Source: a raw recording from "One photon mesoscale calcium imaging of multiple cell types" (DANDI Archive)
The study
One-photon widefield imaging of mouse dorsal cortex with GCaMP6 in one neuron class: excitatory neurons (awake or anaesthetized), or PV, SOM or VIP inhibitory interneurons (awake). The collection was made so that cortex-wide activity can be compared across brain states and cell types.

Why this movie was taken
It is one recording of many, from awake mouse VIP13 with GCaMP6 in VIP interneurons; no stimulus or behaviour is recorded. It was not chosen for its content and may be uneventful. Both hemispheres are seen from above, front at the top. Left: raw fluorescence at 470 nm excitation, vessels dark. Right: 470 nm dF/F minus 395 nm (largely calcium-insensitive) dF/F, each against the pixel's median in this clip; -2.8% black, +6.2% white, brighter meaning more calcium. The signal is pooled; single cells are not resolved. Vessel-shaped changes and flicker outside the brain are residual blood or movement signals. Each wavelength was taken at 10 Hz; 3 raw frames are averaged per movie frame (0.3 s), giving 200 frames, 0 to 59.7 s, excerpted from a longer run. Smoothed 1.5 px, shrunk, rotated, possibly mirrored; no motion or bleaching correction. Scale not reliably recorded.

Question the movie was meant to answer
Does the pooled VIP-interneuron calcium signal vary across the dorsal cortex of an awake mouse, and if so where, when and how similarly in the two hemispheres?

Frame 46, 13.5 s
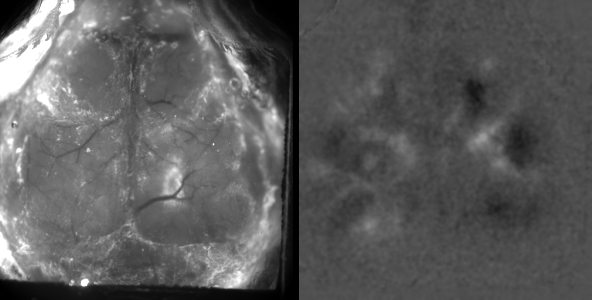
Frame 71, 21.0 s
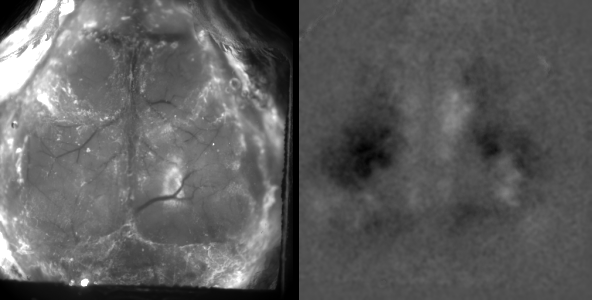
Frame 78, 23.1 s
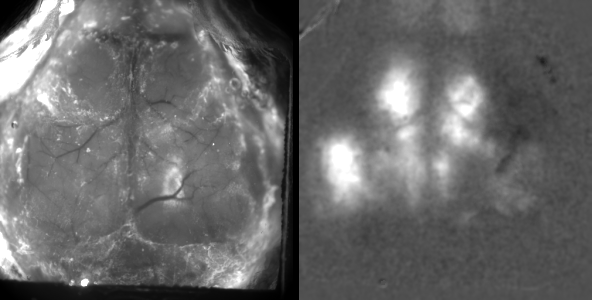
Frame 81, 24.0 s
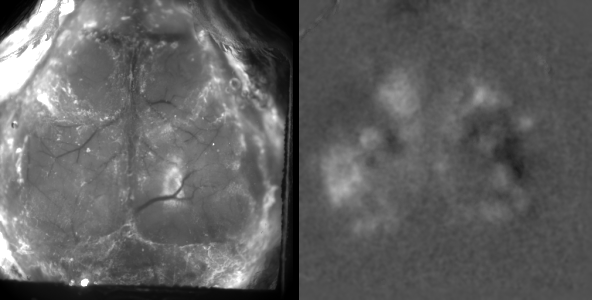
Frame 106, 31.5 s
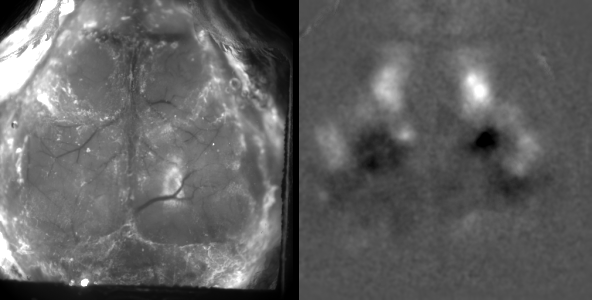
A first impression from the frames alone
The same small frontal site flips between among the strongest rises and focal dips. Seen: compact frontal dips recur at nearly the same paired position at 18.6, 20.4, 38.4, 52.8 and 54.3 s, and mainly in the vessel-bearing hemisphere at 13.5, 47.7 and 59.7 s. Strong frontal peaks at 23.1 and 31.5 s lie on or very close to these sites. The dips often occur while sensorimotor or posterior cortex is active (18.6, 38.4). At 46.2 and 51.0 s the frontal activation has a dimmer core with a brighter rim, and focal dips are present near those cores at 52.8 s. My notes treated each dip separately. Inference: a defined frontal node may be switched in both directions, with SOM inhibition or withdrawn input at its core, rather than the dip being diffuse loss of drive.

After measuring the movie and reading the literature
One restless frontal spot, switching unproven
In one awake mouse, a small paired spot at the front of the cortex had unusually large swings in VIP-interneuron calcium, and nearly all its listed dark moments fell there; those could simply be quiet stretches between bursts, measured against a mid-range reference, and a separate switching-off was not shown.

What cannot be tested comes first: the clip holds no resting baseline, behaviour, SOM signal or direct 395 nm channel, so the cause of the dips is open.

In this one mouse, VIP interneurons show a compact paired frontal patch with unusually large calcium swings; the right patch is the most variable small region in view. All 8 listed right dips and all 5 listed paired left dips lie within 10 px of the same two sites, and 7 of 8 and 5 of 5 are also below the median in 470 nm alone. Three of four listed peaks agree; the right 23.1 s peak is about 22 px away. Placement in secondary motor cortex is plausible but unregistered.

The sites are not on vessels and no drift was found, though the drift test under-reads small shifts. The reference channel contributes to some dips, notably 20.4 s.

The step from 'rises and dips share a place' to 'a node switched in both directions' is not supported. Each pixel is plotted against its clip median, so a strongly varying patch must go negative about half the time. Random-phase movies with the same covariance give frame-based co-location that includes the real values, at the upper edge on the right. Local dips are half the height of rises, outside the surrogate range, and this also holds in unclipped 470 nm. Low stretches last up to 7.5 s and no clear second state appears. Bursts above rest explain this simply; that the low level is rest is inference.

Some measurements go against that reading. Counted as events, right-hand co-location beat 100 of 100 surrogates at three thresholds, while the left did not. Right dips cluster more tightly than peaks (28 of 30 against 12 of 30 frames). A fixed resting map would do this, but so would a fixed suppressed core. Skew exceeds its null on only one side in each channel, and left co-location vanishes in the second half. I therefore hold the ordinary reading at about 70%.

Two supporting claims fail: dips are not significantly tied to posterior or sensorimotor activity, and the dim core with bright rim is clear only on the left at 46.2 s.

None of 5 other movies exceeds surrogates in the frame test. Weaker spots with both signs occur in 1 of 2 other VIP mice and also in SOM and anaesthetised excitatory movies, so this is not specific to VIP cells.

The record reports none of this, and the probable paper could not be opened. The nearest result read is cortex-wide VIP recruitment by reinforcement.

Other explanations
1. Active two-way switching, with SOM inhibition or withdrawn input at the core (about 15%). For: 7 of 8 right and 5 of 5 left listed dips are negative in 470 nm alone, and right dips are tighter than surrogates; at 38.4 s the site is low while its ring is near zero. Against: no clear two states, shallow dips, no significant link to activity elsewhere. SOM was not measured here.
2. Blood-volume signal or 395 nm over-subtraction as the whole cause (about 8%). For: part of the 20.4, 47.7 and 59.7 s dips comes from the 395 nm estimate, and left 35.7 s does so entirely. Against: focal contrast follows 470 nm alone, r 0.95-0.96. 470 nm itself can carry blood signal, so this is not closed.
3. Vessel or movement (about 2%). Against: neither site is on a vessel; no drift found, with a detector that under-reads small shifts.
4. Higher local gain (denser expression or clearer window): a possible contributor to the best explanation, not exclusive. For: slope 1.7-1.9. Against: sites are not brighter in the raw image and residual sd is 0.8-1.15%.
Remaining probability: not enumerated.

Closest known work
Nearest opened: PMC9683790 (passages read): VIP neurons across dorsal cortex incl. M1/M2 are recruited together by reward and punishment. Same: cell class, cortex-wide scope. Differs: two-photon/photometry, task events, no focal frontal dip in the passages read. Left as new: only that, in one mouse at rest, pooled VIP signal has a compact paired frontal patch holding the strongest local swings.
PMC10764905 (passages read): similar 470/395 nm widefield, excitatory cells, network organisation under light anaesthesia; no frontal event in passages read.
PMC7617973 (passages read): mouse M2 divides into anterior and posterior premotor areas; makes a compact frontal module plausible. No VIP imaging; our site is not atlas-registered.
PMC9687960 (passages read): review naming baseline fluctuation and haemodynamics as widefield confounds.
PMC11116703, PMC10174627, PMC7179949 (openings only): decomposition of widefield data into compact components; not opened.

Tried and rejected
Uniform-scatter null: too easy, any high-variance patch beats it. Vessel: rejected. Drift: none found, weak detector. Link to posterior or sensorimotor activity: not significant; posterior mean was lower in low-site frames. Two-state mixture: about equal to one skewed distribution. Low-percentile baseline: support only, partly by construction. Clipping as cause of the shallow dips: rejected, same ratio in unclipped 470 nm. Excerpt choice: re-medianing each half keeps the right site at (90,180) and (90,182) with co-location 0.67 and 0.93; the left moves from (95,95) to (93,86) and its co-location collapses to 0.07.

